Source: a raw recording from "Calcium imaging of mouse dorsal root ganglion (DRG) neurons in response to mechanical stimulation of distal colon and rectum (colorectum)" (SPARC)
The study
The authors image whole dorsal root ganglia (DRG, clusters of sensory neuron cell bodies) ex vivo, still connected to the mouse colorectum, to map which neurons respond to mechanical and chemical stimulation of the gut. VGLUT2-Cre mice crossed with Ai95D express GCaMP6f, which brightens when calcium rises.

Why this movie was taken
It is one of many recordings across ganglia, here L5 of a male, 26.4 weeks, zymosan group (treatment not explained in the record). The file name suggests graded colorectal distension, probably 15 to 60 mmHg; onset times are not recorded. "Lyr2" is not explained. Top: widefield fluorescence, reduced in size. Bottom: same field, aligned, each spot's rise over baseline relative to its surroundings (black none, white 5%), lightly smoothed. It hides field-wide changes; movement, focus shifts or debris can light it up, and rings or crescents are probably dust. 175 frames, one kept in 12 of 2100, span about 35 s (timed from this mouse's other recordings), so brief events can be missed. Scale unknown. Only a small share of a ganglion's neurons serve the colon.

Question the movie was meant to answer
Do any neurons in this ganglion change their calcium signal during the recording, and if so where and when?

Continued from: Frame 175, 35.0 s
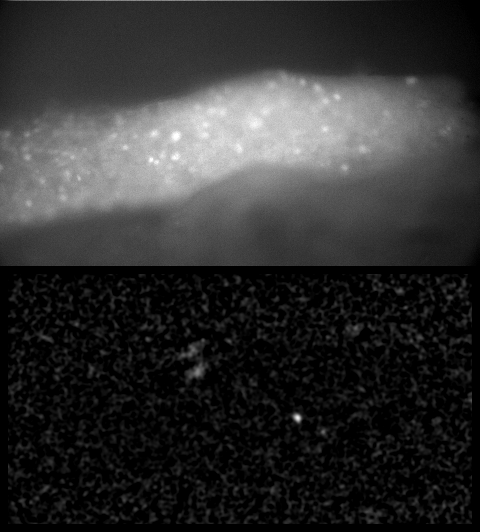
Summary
This L5 ganglion holds sensory somata whose peripheral axons carry spikes from targets, for a small minority the colorectum. Spikes that invade a soma open calcium channels, GCaMP6f brightens, and clearance of calcium dims it.

Most somata stayed at baseline. One compact source at a margin, probably a small neuron, was high from 0 s, began to fade near 4.4 s and was gone by about 12.3 s. It rose again from 14.3 s, peaked near 15.5 to 15.9 s, partly cleared, rose from 17.9 s to a third peak near 19.3 to 19.5 s and was almost at baseline by 22.3 s. It reactivated weakly at the same point from 34.2 s. A second, larger soma slightly deeper inside the same margin brightened weakly near 14.5, 24 and 27.6 to 28.4 s, then clearly near 33.4 and 34.8 s.

The tissue was displaced from 12.9 s, then at about 19.3 to 24.1 s and, further, at 25.9 to 30.7 s. This ganglion's other distension recording has matching shifts and its fluid-flow recordings do not, so the last two probably mark pressure steps. Crescents and split patches fit dust and tissue movement better than firing.

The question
Yes: two cells near one margin probably changed their calcium. The first is high at 0.0 s, absent at 12.9 s, high at 19.5 s, absent at 27.2 s and weakly raised at 34.8 to 35.0 s. The second changes faintly at 14.5, 24 and 28 s and clearly from 33.0 s. Recurrence at fixed points while neighbours hold steady supports calcium over movement. The first source is only about two thirds as wide as typical clear somata here, so a particle or a cut-across axon is not fully excluded. No pressure trace is recorded. If the displacements do mark distension, neither cell follows it: the first was active before them and silent during the largest, and the second fired most after they ended. Saturation of the map hides true peaks, sparse sampling can miss brief events, and field-wide changes are hidden.

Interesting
1. The first cell was active in episodes lasting seconds, already under way at 0 s, and it lost calcium through both late displacements. This suggests ongoing or spontaneous input, perhaps promoted by inflammation. In the same preparation L5 held only 7 of 791 colorectal afferents, all high-threshold (PMC6513768), so this cell may not serve the colon. Confidence is moderate in the episodes, low in the cause. Recording without distension, then cutting the nerve or applying tetrodotoxin, in zymosan and control mice, would separate these.

2. The second soma's clear bursts rose and fell within about 0.6 s, whereas the first cell's decays had time constants of about 4.5 and 2 s. They may differ in spike trains or calcium clearance. The second soma also flashes in both fluid-flow recordings of this ganglion but not in its other distension recording, so intermittent spontaneous firing is likelier than tuning to stretch. Confidence is moderate in the difference, low in the explanation. Evoking equal spike counts in both while imaging every frame, then identifying their subtypes, would test this.

3. Both active cells were dim or invisible at rest, while many brighter somata stayed silent, so resting brightness did not predict activity. Bright cells may carry more sensor, have high resting calcium or lack input. Confidence is low with two cells. Nerve stimulation would test responsiveness, colonic retrograde tracing would identify gut afferents, and a calcium-independent reference label would separate sensor level from resting calcium.

